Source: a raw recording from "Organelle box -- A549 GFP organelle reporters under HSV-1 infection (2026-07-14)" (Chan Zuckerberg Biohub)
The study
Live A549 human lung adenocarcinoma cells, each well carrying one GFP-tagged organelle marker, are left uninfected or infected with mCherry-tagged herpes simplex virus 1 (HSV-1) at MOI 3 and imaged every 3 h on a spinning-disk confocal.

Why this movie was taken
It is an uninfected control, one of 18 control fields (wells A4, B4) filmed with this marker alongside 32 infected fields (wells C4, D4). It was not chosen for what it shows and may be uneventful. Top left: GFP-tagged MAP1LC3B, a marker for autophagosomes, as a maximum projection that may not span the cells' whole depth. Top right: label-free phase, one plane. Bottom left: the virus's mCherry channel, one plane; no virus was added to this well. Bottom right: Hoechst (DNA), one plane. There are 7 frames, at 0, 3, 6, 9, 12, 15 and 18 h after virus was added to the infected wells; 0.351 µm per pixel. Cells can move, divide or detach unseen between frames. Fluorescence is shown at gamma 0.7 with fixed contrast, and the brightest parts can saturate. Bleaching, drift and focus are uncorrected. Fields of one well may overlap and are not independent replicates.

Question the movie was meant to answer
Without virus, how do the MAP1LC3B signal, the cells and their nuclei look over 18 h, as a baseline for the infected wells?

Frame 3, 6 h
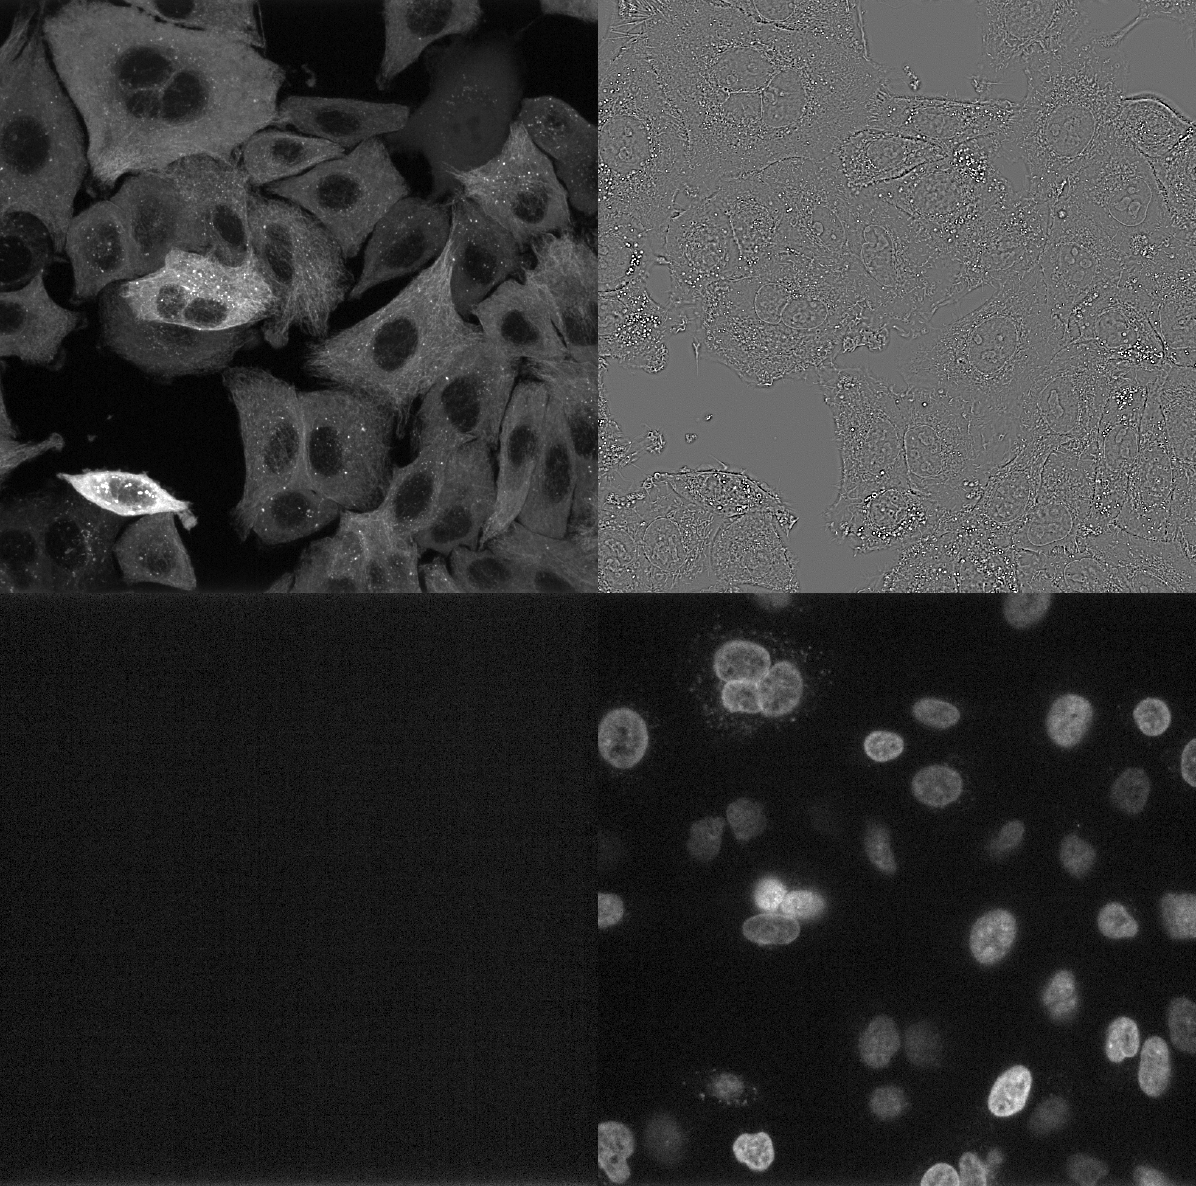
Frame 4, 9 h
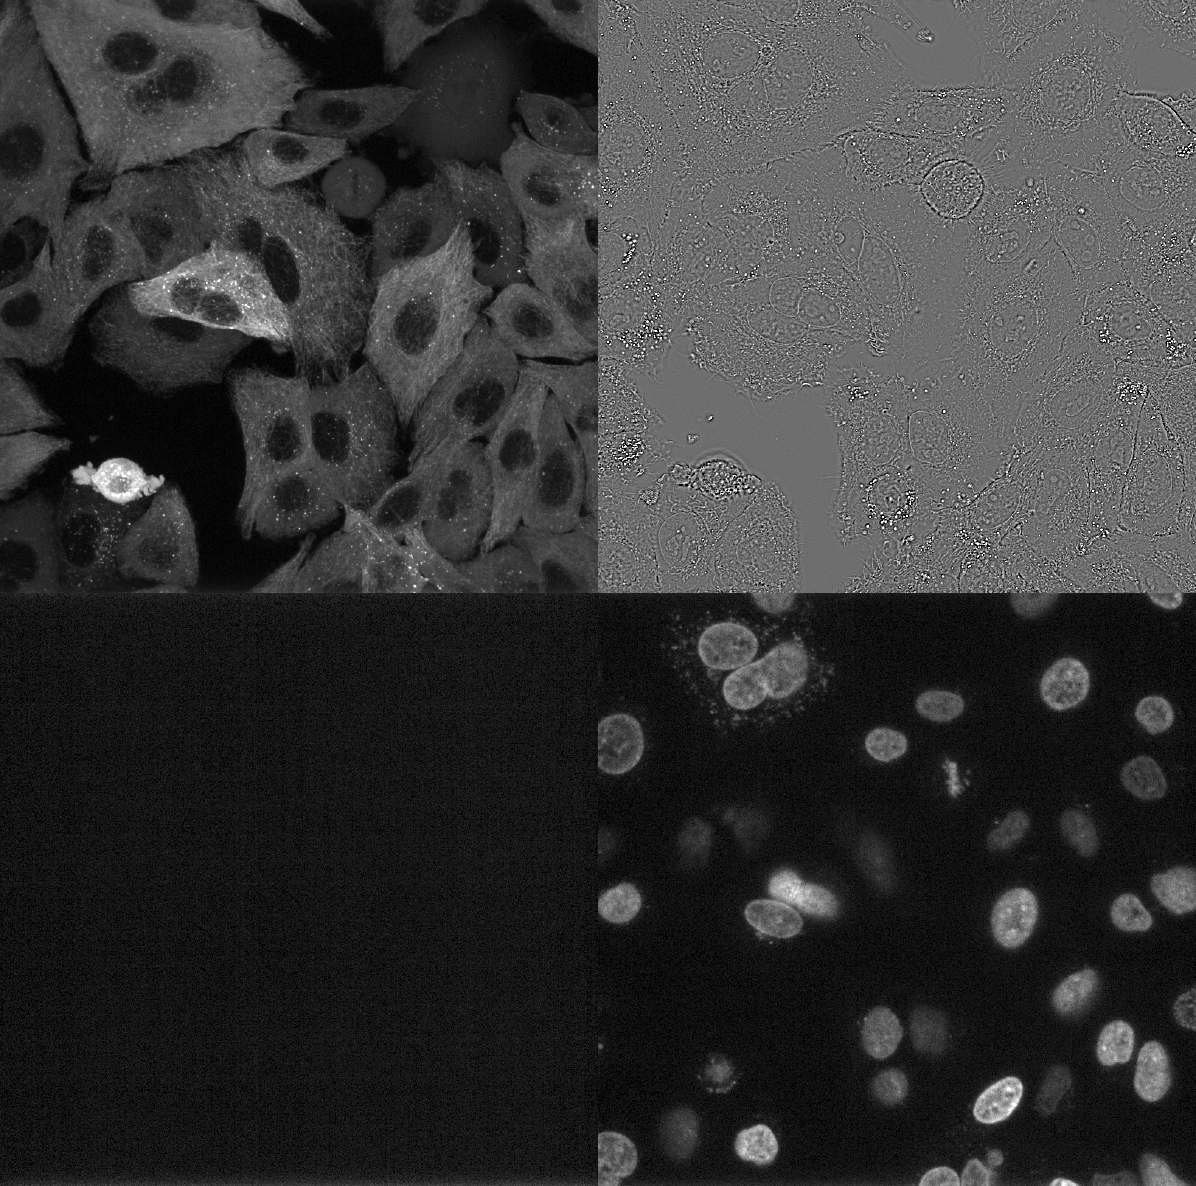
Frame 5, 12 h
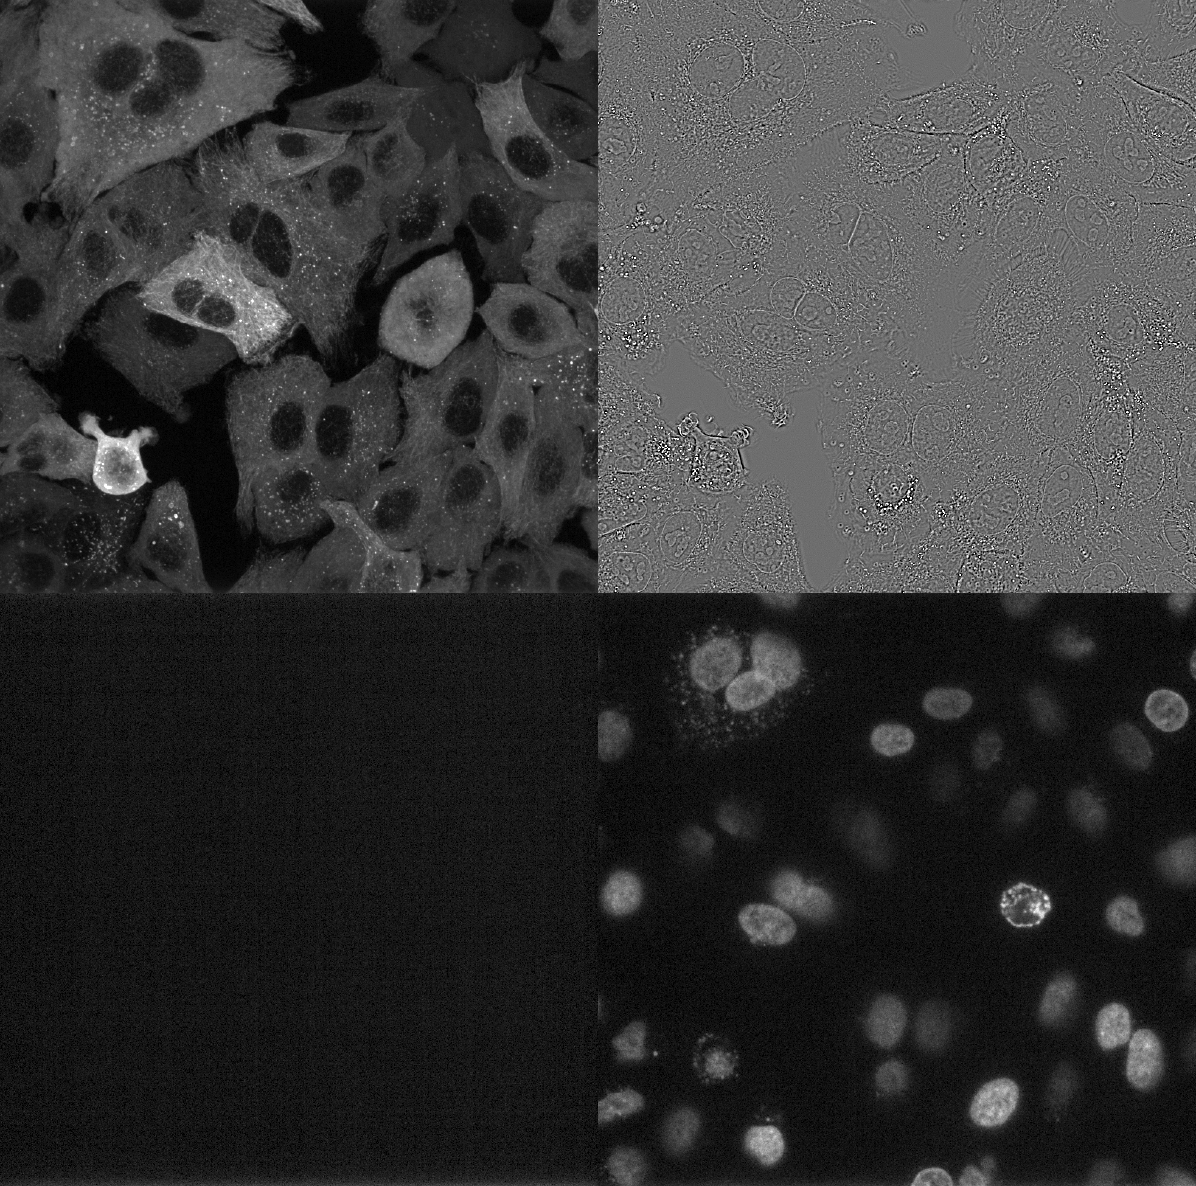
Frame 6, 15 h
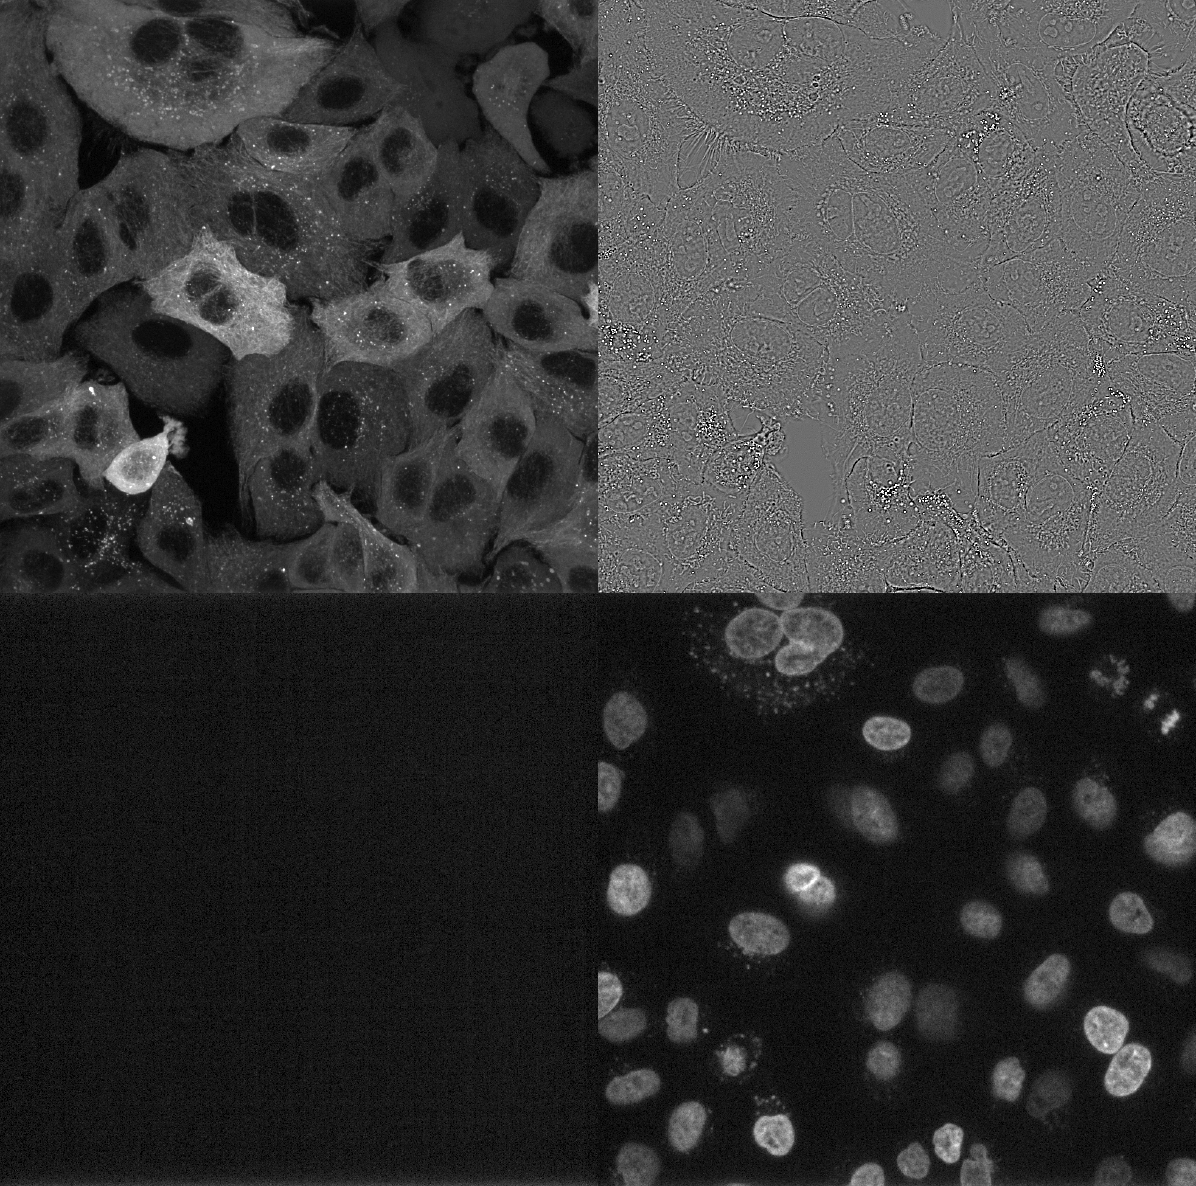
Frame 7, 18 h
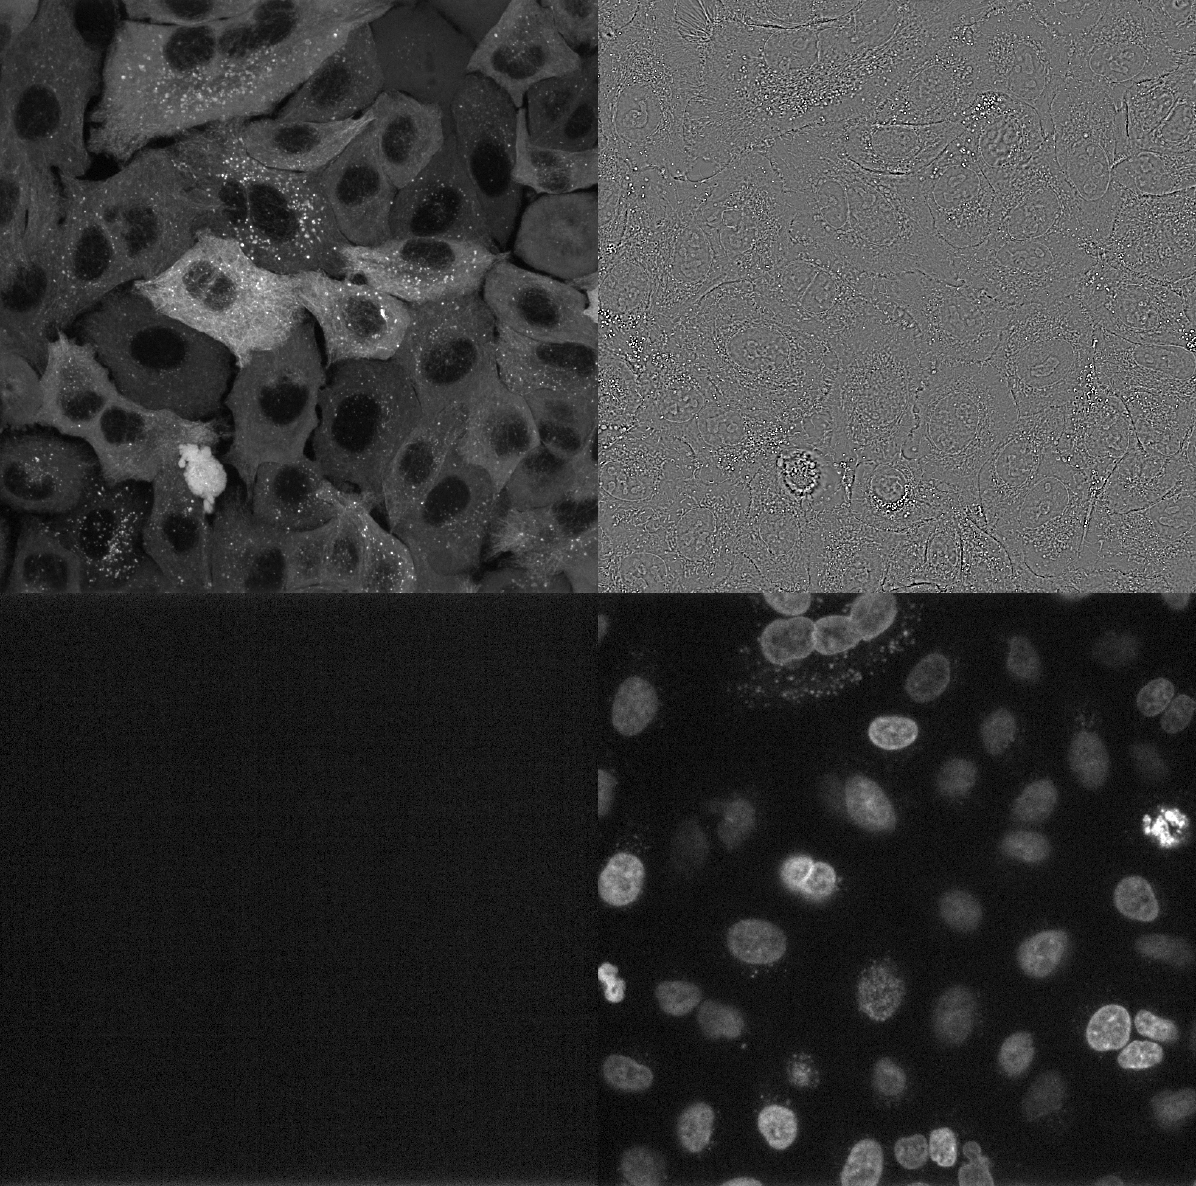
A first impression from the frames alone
One uninfected cell gains many large perinuclear LC3B puncta within 3 h while its bright neighbour does not. At 15 h this cell holds scattered small puncta and marginal LC3B filaments. At 18 h it holds dozens of large puncta around its nuclei, and the fringe filaments are less obvious, while the touching bright binucleate cell stays mostly diffuse. Puncta are known to reflect both formation and clearance. One inference is that filament-bound LC3B serves as a reserve that a cell-intrinsic trigger, such as damaged organelles or stalled lysosomal fusion, moves onto membranes. In an infected well this surge could be mistaken for a viral effect.

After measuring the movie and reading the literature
Sudden LC3 spot burst in one uninfected cell
In an uninfected culture, one large cell with two nuclei roughly tripled its bright spots of the autophagy marker LC3B between 15 and 18 h, the largest of 532 three-hour changes measured in four control fields, but smaller jumps occur in all four and the cause cannot be told from this recording.

The deciding tests cannot be run on this recording: no clearance reporter, lysosome marker, inhibitor or z-stack is available. What follows establishes an event, not its cause.

In one large uninfected A549 cell with two touching nuclei, strong GFP-LC3B spots number 6 to 17 through 15 h and 48 at 18 h. The share of the cell's signal in spots rises from 3.7% to 12.8%. The spots gather around both nuclei. The faintest detectable spots rise only from 62 to 81, so much of the surge is weak spots becoming strong.

Among 532 three-hour nucleus-steps in four control fields, this one ranks first at all five thresholds tested, and first of 461 after unreliable links were removed. At the main threshold it gains 26 spots against 13 for the next. It still sits on a spectrum: 12 of 461 stable steps gain at least 10 spots, spread over all four fields. None of 82 steps in the one infected field opened is as large. Nor is the event private: two cells on the right gain 10 to 12 spots, and both A4 fields rise on average. The bright neighbour does not surge, but it was itself spotty at 0-9 h.

The proposed filament reserve is not supported. Median diffuse signal falls about 10%, continuing a decline since 3 h, but total diffuse signal changes by +2 to +5% across four outline sizes, texture does not drop and some fringe filaments persist. Area growth, background and an incomplete projection leave it open. Refractile granules ring the nuclei before the surge, but their overlap with LC3 spots is weak, so lysosome damage is a guess. A line between the nuclei at 3 and 6 h could suggest later fusion, yet that signal was also low at 0 h.

Could the projection have made it? A field-wide focus change could not, since sharpness moved 5%. A local shift of organelles into the imaged depth is unlikely for a fourfold rise but is not excluded. Gamma was inverted; saturation at 18 h would only understate the rise.

The record reports no such analysis. The nearest opened paper, PMC7679376, already shows highly variable baseline autophagosome content between cells. What is left as new is one timed example with its rank. The best reading is an extreme basal LC3 rise of unknown cause, and a caution that a punctate cell is not by itself evidence of infection.

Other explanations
Rivals 2, 3 and 6 are possible causes within the main explanation, so percentages overlap.
1. Filament-bound LC3B as a reserve (about 7%). Against: median signal per area falls about 10% (9-10% across outlines), but the fall began at 3 h; total diffuse signal does not fall, changing +2 to +5% at four outline sizes (154,730 to 158,741 at the drawn outline); texture and some fringe filaments persist. Area also grew about 7%, background rose and the projection may be incomplete, so not excluded.
2. Lysosome damage or single-membrane conjugation (about 20%). For: refractile granules ring the nuclei at 15 h. Against: weak coincidence with LC3 spots at 18 h (r = 0.03 unshifted; best 0.10 within 2 px, searched; shifted-null SD 0.024), and ring texture shows no clear change. One phase plane against a GFP projection makes this a weak test.
3. Blocked clearance (about 20%). Untestable here.
4. Depth or projection change (about 8%). Against: a check total spot signal rises about fourfold in this cell while field sharpness moves 5% and its Hoechst focus hardly changes from 15 to 18 h. Not excluded without the stack.
5. Aggregates (about 7%). No lipidation-defective control.
6. Delayed response to cell-cell fusion (about 7%). For: a line between the nuclei at 3 and 6 h (peak between nuclei 18.4, 22.2), lower at 9 h (6.9). Against: it is also low at 0 h (9.8), and 12.9 at 12 h, fitting overlap or a folded binucleate cell.

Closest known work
Nearest: PMC7679376 (opened at matched passages). Single-cell RFP-GFP-LC3B in human mammary cells shows highly variable baseline autophagosome content. Same: baseline differences between cells. Differs: sorted populations and a dual reporter; the passages read follow no single cell through a surge. Left as new: only the timed example of one uninfected A549 cell and its rank among 532 steps.
PMC2843706 (opened at matched passages): LC3 binds microtubules; starvation raises autophagosome-associated relative to soluble EGFP-LC3 in HeLa; nocodazole increases HeLa puncta. Same: soluble-to-spot shift. Differs: imposed treatments.
PMC10561555 (opened at matched passages): lysosome-damaging drugs relocalise GFP-LC3A within 12 min. Same: fast redistribution. Differs: drug-induced, LC3A, MCF10A.
PMC6625982 (not opened; listing and opening lines): title says LC3-positive structures are prominent in autophagy-deficient cells, a caution about equating spots with autophagosomes.

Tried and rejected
Field-wide focus or display change as the whole explanation: sharpness moves 5% while target spot share more than triples. A local depth change is not excluded.
Threshold or tracking artefact: the target ranks first at five thresholds and after filtering unstable links. The second-ranked step at threshold 5 (A4_5, 6 h, +24) was an unstable link and dropped out.
Strictly one-cell event: rejected.
Raw local spot density as ranking: rejected, because bright cells dominate a fixed threshold.
Convincing match of LC3 spots with refractile granules: not found.
Mitosis of the target: nuclei are interphase in all seven frames.
Virus: none added; mCherry field levels unchanged.
Withdrawn from my first draft: that the A4_6 cell reaches a comparable spot density. Its nuclei reach shares of 0.109 and 0.087, against 0.169 in the target.

